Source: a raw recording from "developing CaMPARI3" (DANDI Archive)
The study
CaMPARI is a fluorescent calcium sensor that violet light converts permanently from green to red while calcium is high. Its fluorescence also dims reversibly on binding calcium, the opposite sign to GCaMP. To develop CaMPARI3, the authors expressed CaMPARI1 and candidate variants in mice with viral vectors and compared them by two-photon imaging of living visual cortex.

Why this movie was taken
It is one of many such recordings. Living mouse phpV10-7 (P60) expresses CaMPARI1 variant 10 after retro-orbital injection of a PHP.N-capsid virus. Imaging was at 950 nm, 120 µm deep by the recording's name, during visual stimulation of unrecorded type and timing. Left: fluorescence; active neurons should darken. Right: same area, fall below each pixel's 85th percentile in noise units (1 black, 10 white), so a calcium rise should light up. The clip lasts 59.6 s (150 frames, 0.4 s apart, each averaging 12 raw frames), smoothed in time and space. It is a 172x172 px crop of a 512x512 field, enlarged 2-fold, placed using the authors' traces rather than at random. Scale unknown. Motion and bleaching are uncorrected; noise, tissue movement, stray light or vessel shadows can also appear in the right panel. No structures are labelled.

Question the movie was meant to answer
Does this variant's fluorescence report neuronal activity in living cortex during visual stimulation, and if so where and when?

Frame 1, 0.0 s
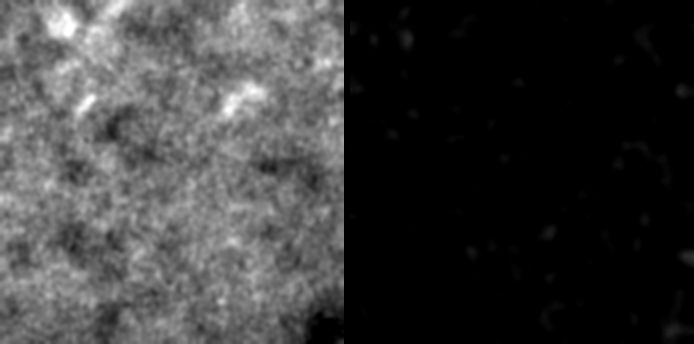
Superficial visual cortex is near its fluorescent ceiling here, the state expected when its neurons are quiet. At about 120 µm, probably near the layer 1/2 border, axons, dendrites and synapses intermingle as neuropil around cell bodies, glia and capillaries. The blood-borne virus has delivered the CaMPARI variant, so sensor fills many of these processes: the finely mottled background is probably neuropil too fine to resolve, with noise on top. The brightest compact body is probably a strongly expressing soma, and the oblique strand beside it a piece of dendrite. The kinked bright body some way off is as wide as a soma, so it is probably a second cell cut at its edge, and the small bright segment between them may be another edge or process. Brightness here reports sensor amount as well as calcium. Dark patches may be unlabelled cells, nuclei or vessels, and the very dark corner is probably a vessel or its shadow.

When visual input makes a neuron fire, voltage-gated channels admit calcium, which binds the sensor's calmodulin and dims it; pumps and exchangers then clear the calcium and fluorescence recovers over seconds. The experiment asks whether this dimming is detectable in vivo.

The fall map is almost black, with only faint scattered specks that look like noise, and no cell-shaped response. Bleaching could help, since early frames would be the brightest, so this argues against strong activity without proving silence.

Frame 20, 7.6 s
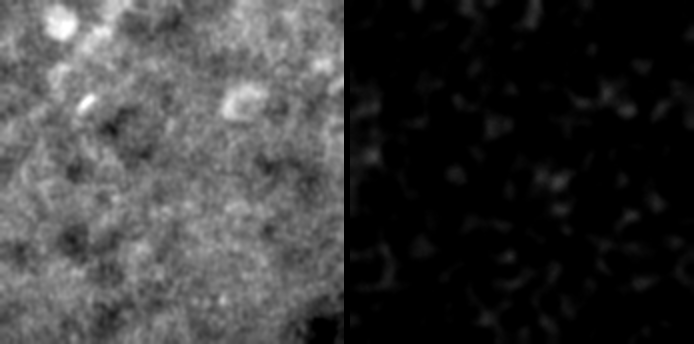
The cortex still shows no clear neuronal calcium response; the main changes are a brief field-wide dimming and the slice of one cell that lies in focus. The kinked body now looks like a rim around a darker centre, so it is more likely a soma with sensor in a thin shell of cytoplasm around a sensor-poor nucleus. Breathing, pulse or a slight shift of the animal probably moved the brain through the focal plane; calcium alone would dim a cell without reshaping it.

The fall map brightens weakly near 2.4 s, goes almost black by 4–5 s, then lights up in scattered patches as the whole field loses about 2% of its brightness at 6.0–6.4 s, and fades to fewer patches by 7.6 s. Shared synaptic input to the neuropil could do this, and so could a small movement or a change in blood volume above the plane. The patches fill no soma. By 7.6 s the rim-shaped cell has lost about a sixth of its brightness above its surroundings, but parts of its outline keep their brightness as its shape changes, so this is poor evidence of firing.

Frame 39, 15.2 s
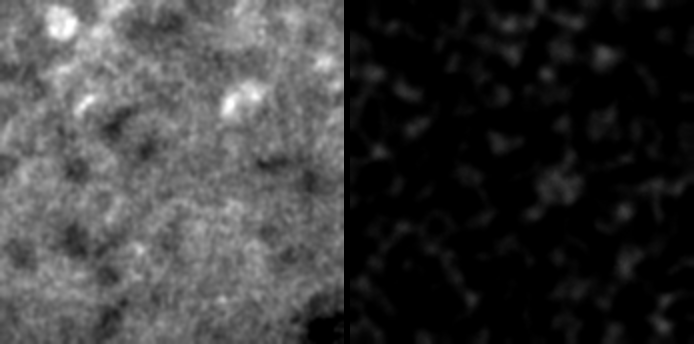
The superficial cortex shows no local calcium rise that stands out from its background fluctuations. The whole field dims by about 2% twice, near 12 s and 14.4 s, and partly recovers after the first. Shared synaptic input, slight movement or blood-volume change could each do this. Near the end of the second dip the fall map shows a roundish, roughly soma-sized patch in the neuropil below the rim-shaped cell, strongest at 14.8 s and still present at 15.2 s; a smaller fall lay at nearly the same place at 7.2–7.6 s. A modestly expressing soma, or a knot of dendrites and axons, could dim there whenever its neurons fire. Yet its fall is no deeper than equal-sized pieces of neuropil elsewhere reach, no cell outline stands out at that site, and other specks appear at the same moment, so noise or slight movement is likelier.

The labelled cells give no sign of firing. The rim-shaped soma gets brighter rather than dimmer and changes from a ring to a lobed arc, which fits another small focus shift. The compact soma dips by about 4% with the field at 14.4 s and is recovering by 15.2 s.

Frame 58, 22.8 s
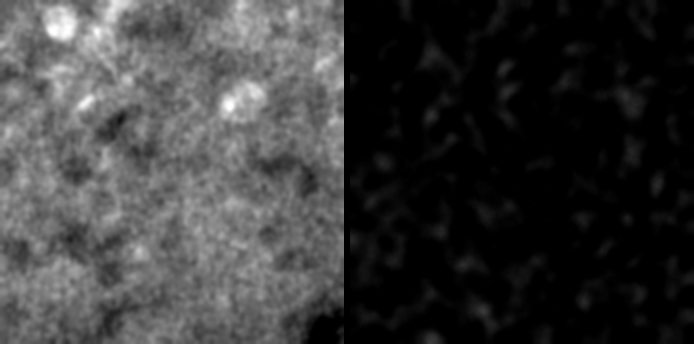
The cortex still shows no calcium rise that can be assigned to a neuron, and the candidate response has gone. The roundish patch below the rim-shaped cell shrinks to a small spot at its edge by 16.4 s and is lost by 17.6 s, without returning. A brief burst of activity in local neuropil could end this way as pumps clear calcium, but scattered falls elsewhere also fade together by 16.4 s, which points to a field-wide cause such as noise or slight movement.

The rim-shaped cell supports that reading: it alternates between a lobed arc and, at 20.4 and 22.8 s, a fuller ring around a darker centre. This strengthens its identification as a soma with a sensor-poor nucleus, sliced at shifting depths. Weak falls at 21.6 and 22.8 s also coincide with a deepening dark patch, perhaps a capillary, where a calcium signal is unlikely. The compact soma stays bright, with no sign of firing.

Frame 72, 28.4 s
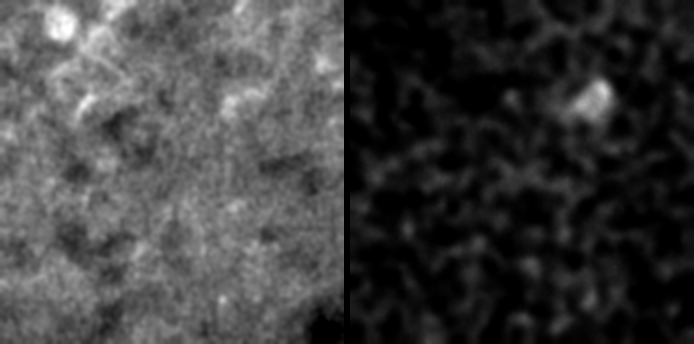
The rim-shaped neuron now gives the first convincing candidate calcium response. Its soma stays bright through 27.6 s, starts to dim at 28.0 s and by 28.4 s has lost about a third of its brightness above the surrounding neuropil, while the fall map lights up a compact, cell-sized patch at the same place, far stronger than any earlier fall. A drop within about 0.8 s fits a burst of action potentials: voltage-gated channels open, calcium floods the cytoplasm and binds the sensor, which dims. The arched outline persists as it darkens, as calcium would leave it. The compact soma does not darken, so a general loss of light cannot explain it.

The surrounding field also drops by nearly 3%, the deepest shared dip so far. Synaptic activity arriving together could do this as local neurons fire; movement or a blood-volume change could too. Movement remains a rival for the soma as well, because a fine strand near the compact soma looks sharper now. But the same strand was just as sharp at 26.4–26.8 s, when the rim-shaped soma was bright, and the pattern of structures elsewhere in the field is no more altered than usual. That favours calcium. Without stimulus timing, a visual trigger is a guess.

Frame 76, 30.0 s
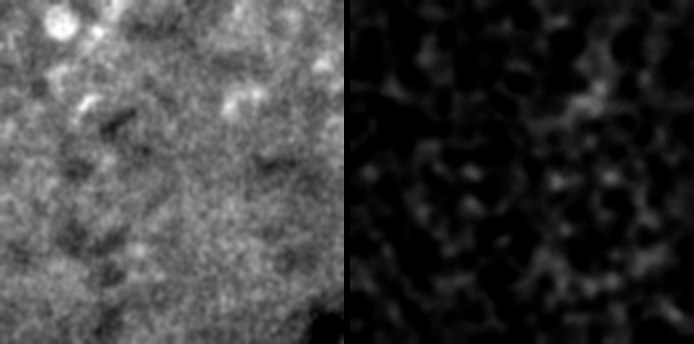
The rim-shaped neuron is recovering from its dimming, as expected if its calcium rise was brief. At 28.8 s its soma has lost nearly half of its brightness above the surrounding neuropil, and almost the whole cell body takes part. The fall stays strong at 29.2 s, weakens at 29.6 s and leaves only a streak by 30.0 s, while the arc brightens again into two lobes. About 60% of the loss is regained by 30.0 s, with half back within roughly a second. If this was a burst of firing, pumps and exchangers would be drawing calcium down and the sensor would be releasing it. Smoothing in time blurs the exact rates.

The recovery does not exclude movement. The fine strand near the compact soma is sharp at 28.4 and 28.8 s and blurs as the fall fades, and the soma returns as an open arc rather than a full ring. But that strand also sharpened shortly before the event without any dimming of this soma, and the dim soma kept its outline, so a focal shift alone explains the fall poorly. Calcium is the better reading, because the compact soma also stays bright. Weak spots in the neuropil look like noise or shared dimming of the field.

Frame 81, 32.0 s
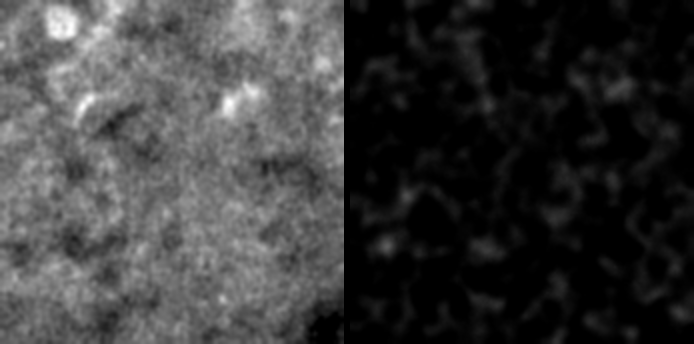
The rim-shaped neuron has completed its recovery and appears to be back in a low-calcium, bright-sensor state. Its two-lobed arc brightens steadily from 30.0 to 32.0 s, and the streak over it in the fall map breaks up by about 31.2 s, leaving only a faint spot at its edge. The earlier dimming was therefore reversible, which rules out bleaching or permanent photoconversion as its cause and fits calcium leaving the sensor after a brief burst. A returning focal plane would also reverse it.

The tissue is still shifting slightly: the compact soma now shows a mottled rim around a slightly darker centre, the short segment beside the dark patch curves into an arc, and the oblique strand becomes more continuous. These changes bring no strong fall, so modest shifts need not mimic the 28.4 s event; that tilts me slightly toward calcium. The curved segment may be another soma's edge.

Weak neuropil falls drift and fade, with no new cell responding.

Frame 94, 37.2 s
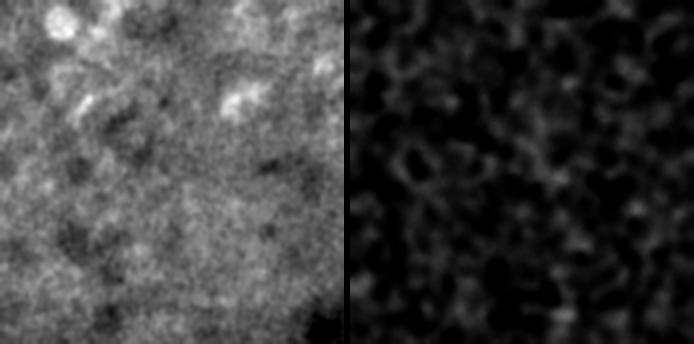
The rim-shaped neuron stays in its bright, low-calcium state, with no second burst in the five seconds after its recovery. By 34.4 s its soma closes into a nearly complete ring around a darker centre, then opens again into a broad arc by 37.2 s, and no strong fall appears over it. This is the outline I had hoped to see after the 28.4 s dimming. It shows that the cell is intact and that ordinary focus shifts reshape it without darkening it much, which modestly strengthens the calcium reading. A larger shift at 28.4 s is still possible.

The surrounding neuropil shows weak falls at 33.6 s, almost none at 34.4 s, then a faint field-wide mesh by 37.2 s. Synaptic input arriving together could dim many fine processes slightly, but a small loss of light, movement or bleaching would look the same. The compact soma stays bright, so the one candidate response remains isolated.

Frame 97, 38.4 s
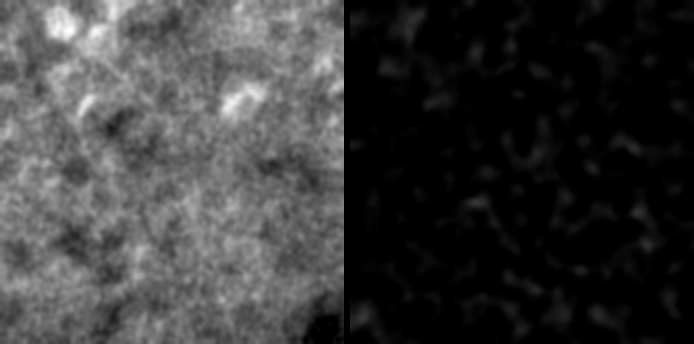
The neuropil returns almost to its bright, low-calcium baseline, and no neuron fires detectably. The faint field-wide mesh of falls persists at 37.6 s, thins by 38.0 s and is nearly gone by 38.4 s. If weak synaptic input had raised calcium in many fine processes, pumps and exchangers could clear it this fast. But the fading is shared across the field and coincides with another change of shape, so a small tissue movement, or a slight change in collected light, explains it at least as well. It does argue against bleaching as the mesh's main cause, because bleaching would not reverse.

The rim-shaped neuron stays bright while its broad arc narrows into a cleaner arch over a darker centre, and the short segment curves again beside a deepening dark patch. Both fit a slightly different slice through the cells. A vertical streak in the neuropil between them lasts until 38.0 s, then breaks up; it never takes a soma's shape.

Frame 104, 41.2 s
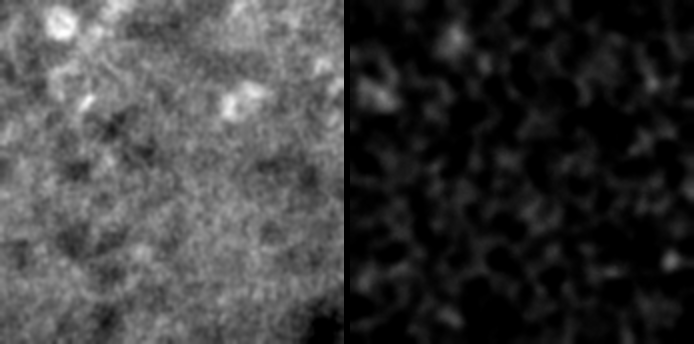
The neuropil dims weakly again across the field, while the rim-shaped neuron stays bright and shows no second burst. After a near-silent map at 38.8–40.0 s, scattered falls appear at 40.4 s and become a field-wide mesh by 40.8–41.2 s. Synaptic input shared by many fine axons and dendrites could raise calcium this way, but this second mesh in a few seconds also fits repeated tissue movement or a small loss of light.

Two patches stand out above the mesh: one at the lower end of the oblique strand, which loses brightness, and one in the neuropil beyond the short segment. Local dendritic calcium is possible, but neither patch outlines a cell, and both are far weaker than the 28.4 s event.

The compact soma now opens into a clear rim around a darker centre, probably its nucleus, so the focal plane has shifted. That this shift leaves the rim-shaped soma bright again modestly favours calcium at 28.4 s.

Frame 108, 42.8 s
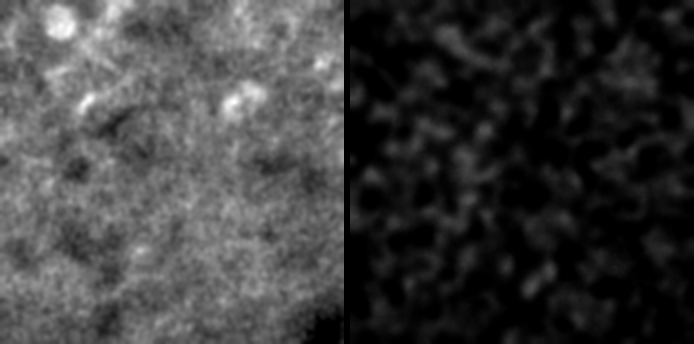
The superficial cortex shows another weak, shared dimming, and no soma gives a calcium response. The fall in the neuropil beyond the short segment fades by 42.0 s, as a small local calcium rise might once pumps clear it. The fall at the lower end of the oblique strand instead draws out into a narrow diagonal streak by 42.0–42.8 s. A dendrite carrying calcium could look like this, but no bright process clearly matches the whole streak, so a strand or vessel edge shifting through focus is at least as likely.

A third faint mesh spreads by 42.8 s. The compact soma meanwhile fills in from a rim to a rounder body, and the paired dark patches beside the short segment change into an oblique slit, probably an obliquely cut vessel. Such reshaping points to tissue movement more than synchronous synaptic input. The rim-shaped neuron keeps two bright lobes, so its 28.4 s dimming remains the only strong cellular candidate.

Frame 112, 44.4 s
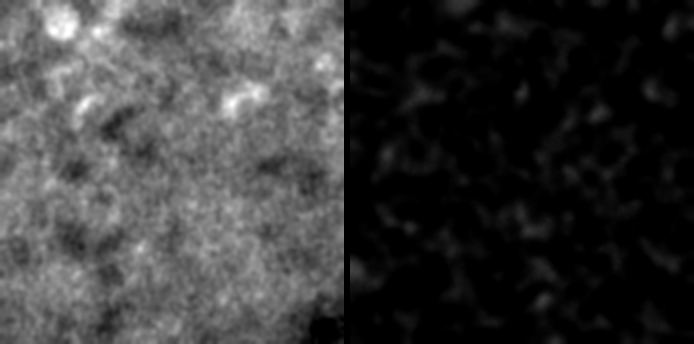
The rim-shaped neuron shows a second, weaker fall, but this one is more likely a changed slice through the cell than firing. A soma-sized patch appears over it at 43.2 s, is clearest at 43.6 s, and shrinks to a spot at its lower edge by 44.4 s. The cell loses nearly a fifth of its brightness above its surroundings, about half the proportion lost near 28.8 s. A small calcium rise cleared within a second could do this. Yet about a third of the soma barely darkens or brightens: its two lobes merge into a thinner arc, and the fall lies where the arc lost thickness. The cell lost a similar share, with a similar change of outline, near 7.6 s. Likewise, a streak falls at the upper end of the short segment as it bends into an arc. Changes of slice can therefore produce moderate falls in this neuron, though not the fall of nearly the whole soma seen at 28.8 s.

A roundish fall in the neuropil below it, close to the 15.2 s candidate, also lasts about a second without a visible cell outline. The field-wide mesh fades alongside both, favouring movement, while the compact soma stays bright.

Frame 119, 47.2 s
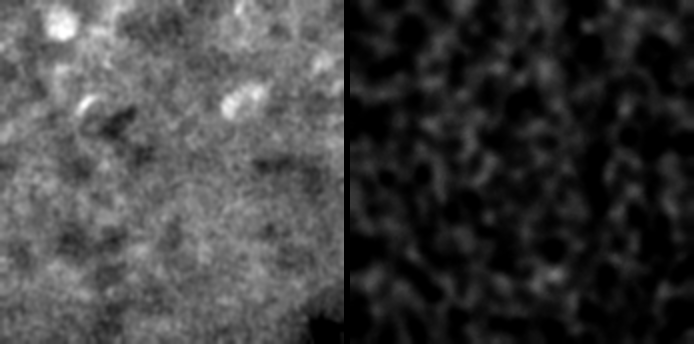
The neuropil far below the rim-shaped neuron, toward the dark corner, shows a weak local fall that could be a second cell's calcium rise. Faint falls are already there at 44.4 s and form an arc by 45.6 s. By 46.4–46.8 s they become a soma-sized loop with one stronger spot, then sink into the background at 47.2 s. A modestly expressing soma could dim in this pattern, because its sensor sits in cytoplasm around a sensor-poor nucleus. The spot falls further than nearly all equal-sized pieces of neuropil do during the clip, so noise alone is not the easiest explanation. No clear cell outline stands out there, though. The spot lies where a small dark patch forms, and bright specks beside it, which had brightened by 45.6 s, fade over the next second as the dark patches beside the short segment reshape into a wedge, so a shift in focus is an equal rival.

The neuropil then dims weakly field-wide by 47.2 s, as in the earlier meshes, again without separating synaptic input from movement or light loss. The rim-shaped neuron fills into a broader, bright body and the compact soma stays bright, so neither appears to fire.

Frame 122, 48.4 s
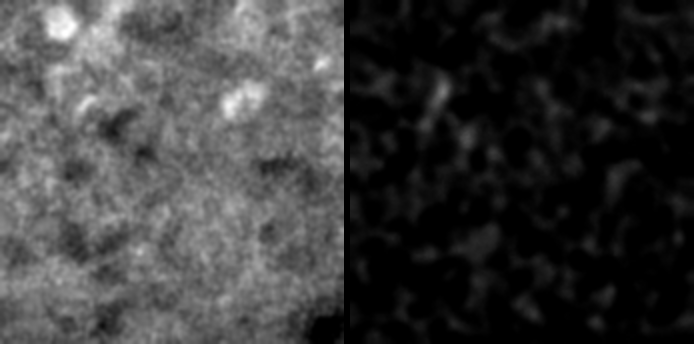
The curved segment beside the dark patch dims locally while the surrounding neuropil returns toward its bright baseline. As the field-wide mesh of falls thins after 47.6 s, a narrow streak emerges along the segment by 48.0 s and remains at 48.4 s, and the segment itself becomes fainter and shorter. Brief calcium entry into a dendrite, or into the cytoplasmic rim of a soma, could dim it this way. But the streak extends beyond the visible segment, and a similar fall accompanied its reshaping near 44 s. The neighbouring dark wedge also breaks into a larger patch and a smaller spot, with a weak fall between them, so a shifted slice past a probable vessel is more likely.

The stronger spot in the candidate cell toward the dark corner lingers through 47.6 s, then fades with the mesh, leaving that response unconfirmed. The rim-shaped neuron and compact soma stay bright, so neither shows detectable firing.

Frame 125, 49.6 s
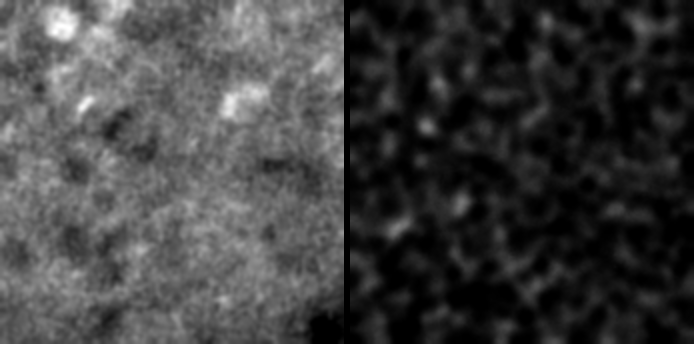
The curved segment regains its brightness while weak dimming returns across the surrounding neuropil, and no soma fires detectably. The streak over the segment weakens by 48.8 s and splits by 49.2 s. By 49.6 s it leaves two spots beyond the segment's ends, with the segment between them now a short, bright rod. A brief calcium rise clearing from a dendrite could restore the middle, but persistent falls at both ends suit a process or soma edge cut at a new depth. The dark patches beside it reshape again, supporting that reading.

A soft, roughly soma-sized fall in the lower neuropil is clearest at 48.8 s, then is absorbed into the field-wide mesh by 49.6 s. A weakly expressing cell could respond this way, but no cell outline appears there, and noise or movement remains likely. The mesh again cannot separate shared synaptic input from light loss. The rim-shaped neuron opens from two lobes into a broad arc without a strong fall, and the compact soma stays bright.

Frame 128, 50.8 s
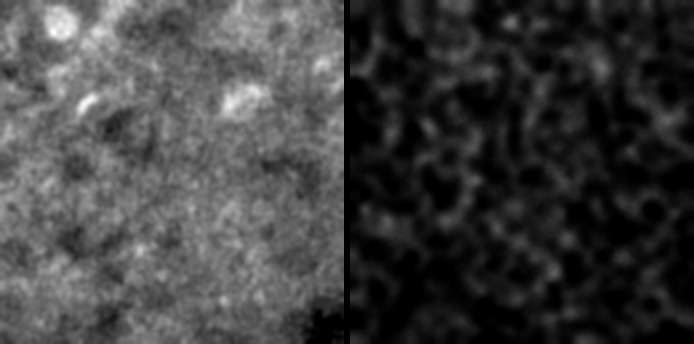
The superficial neuropil stays weakly dimmed across the field, with no soma firing detectably. Two small falls in the neuropil below the curved segment, already present at 49.6 s, stretch toward each other into an oblique streak by 50.4 s, then largely dissolve into the mesh by 50.8 s. Calcium entering a stretch of dendrite and then being cleared could do this, but no bright process marks the path, so a fine structure drifting through focus, or noise, is at least as likely.

The curved segment lengthens into an arc by 50.4 s, and the falls beyond its ends are nearly gone by 50.8 s. The cell edge or process therefore probably returned to focus, supporting the depth-change reading. The rim-shaped neuron fills from an arc into a broader bright body, and the compact soma becomes rounder. Both remain bright, so their calcium is probably low. The persistent mesh still cannot separate synaptic input from movement, light loss or bleaching.

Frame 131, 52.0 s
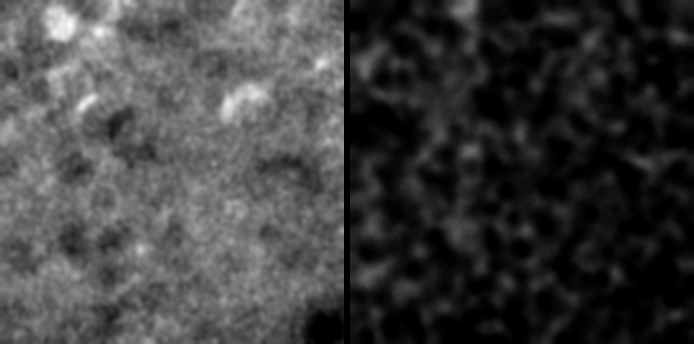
The oblique strand beside the compact soma gives the strongest local fall, while neither labelled soma shows a calcium response. The strand's upper end has lost about a sixth of its brightness above the surrounding neuropil by 51.6 s, compared with 50.0 s, and is only beginning to recover at 52.0 s. If it is a dendrite, local calcium entry could dim it this way. But its visible part narrows as a bright spot beside it sharpens, so a process sliding out of the focal plane is at least as likely.

Weaker falls sit on probable vessels, which carry no neuronal calcium: a hook-shaped fall beside the curved segment at 51.2 s gathers into a small spot by 52.0 s next to a sharpening dark patch, and a thin streak appears over the dark band below the rim-shaped neuron as that band becomes a clearer arch. Moving edges explain these most simply.

The rim-shaped neuron thins from a broad body into an arch over a darker centre, without a strong fall, and the compact soma stays bright. The weak neuropil mesh persists in changing patches and has outlasted the earlier ones. Slow loss of fluorescence may add to movement, noise or weak synaptic input in sustaining it.

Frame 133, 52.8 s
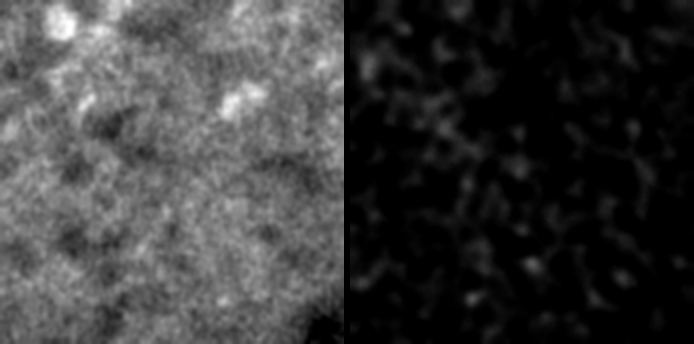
The neuropil recovers much of its brightness over 0.8 s, and no soma fires detectably. The mesh of falls is weaker at 52.4 s and, by 52.8 s, sparse across most of the field. Clearance of calcium from fine axons and dendrites could do this, but so could a small tissue movement, a light fluctuation or a blood-volume change reversing. Bleached sensor would not regain brightness, so bleaching cannot explain the dip itself. The field nevertheless remains about 2% below its brightest levels of the first 20 s, so a slow loss probably runs beneath these fluctuations and makes late dips look stronger.

The oblique strand also begins to brighten again, as a dendrite clearing calcium or a process returning to focus would.

A few compact falls remain or sharpen in the lower neuropil as the mesh fades. They are smaller than a soma and match no visible cell, so noise is likelier than dendritic calcium. The streak on the dark band below the rim-shaped neuron turns down along the band's edge as the band broadens, which again suits a shifting vessel or unlabelled cell. The neuron's arch becomes two bright lobes and the compact soma stays bright, leaving 28.4 s as the only strong candidate response.

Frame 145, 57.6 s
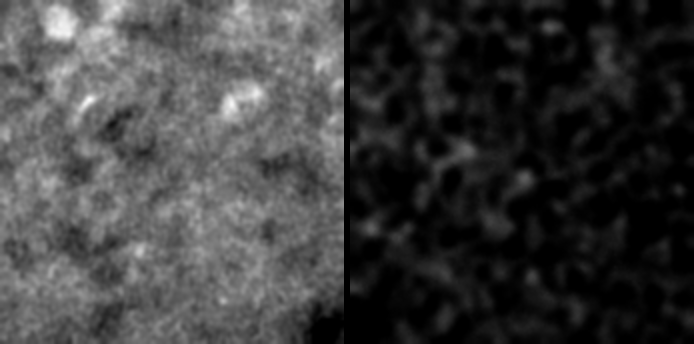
The neuropil dims weakly again across the field after a quieter spell, and no soma shows a clear calcium response. The falls are sparse and faint at 56.0 s, then spread into a mesh by 57.6 s. Field brightness at 56.0 s has returned to within about 1.5% of its early plateaus: the mesh itself is therefore reversible, over a slow loss that bleaching could cause. Shared weak synaptic input, slight movement, light fluctuation and blood-volume change remain possible causes of the dips.

A soft, roundish fall builds over the curved segment from 53.6 to 54.4 s and is largely gone by 55.2–55.6 s. The segment really does darken, to about a quarter less above its surroundings than it regains by 55.6 s. If it is a soma's edge or a dendrite, a brief calcium rise could do this. But it changes from a rod to a thin arc at the same time, and a structure so thin loses light easily when the focal plane moves, so a shifted slice is likelier. Falls at 54.4 s on the dark band below the rim-shaped neuron, and at 57.6 s among the dark patches beside the segment, suggest vessel edges moving. The rim-shaped neuron and compact soma stay bright.

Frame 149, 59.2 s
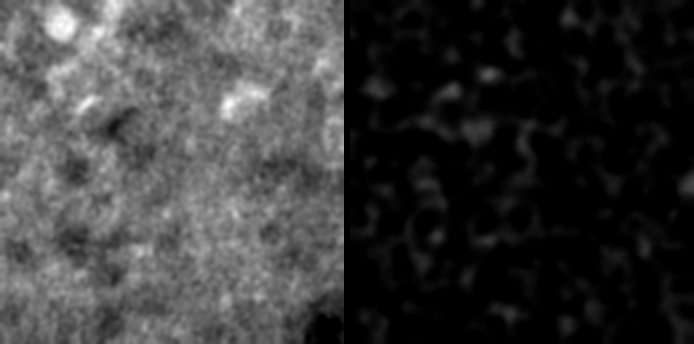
The neuropil ends this stretch brighter again, with no soma firing detectably. The weak mesh of falls persists through 58.4 s and is sparse by 59.2 s, so these dips reverse and bleaching cannot cause them. The field's quiet level is still about 1.5% lower than in the first 20 s, so a slow loss, perhaps bleaching, lies underneath.

The curved segment repeats its behaviour near 49 s. A fall over it at 58.0–58.4 s splits by 58.8 s into spots beyond its two ends, while the segment shortens from an arc to a bright rod. Calcium in a dendrite could dim its ends, but the neighbouring dark patches merge into a hook with a fall beside it, so a shifted slice past a probable vessel is likelier.

The rim-shaped neuron thins from lobes into an arc without a strong fall, and the compact soma stays bright. Its neighbour's 28.4 s dimming, in the rim-shaped cell, therefore remains the only strong candidate: good evidence that the variant can report activity, but one event without stimulus timing cannot establish a visual response.

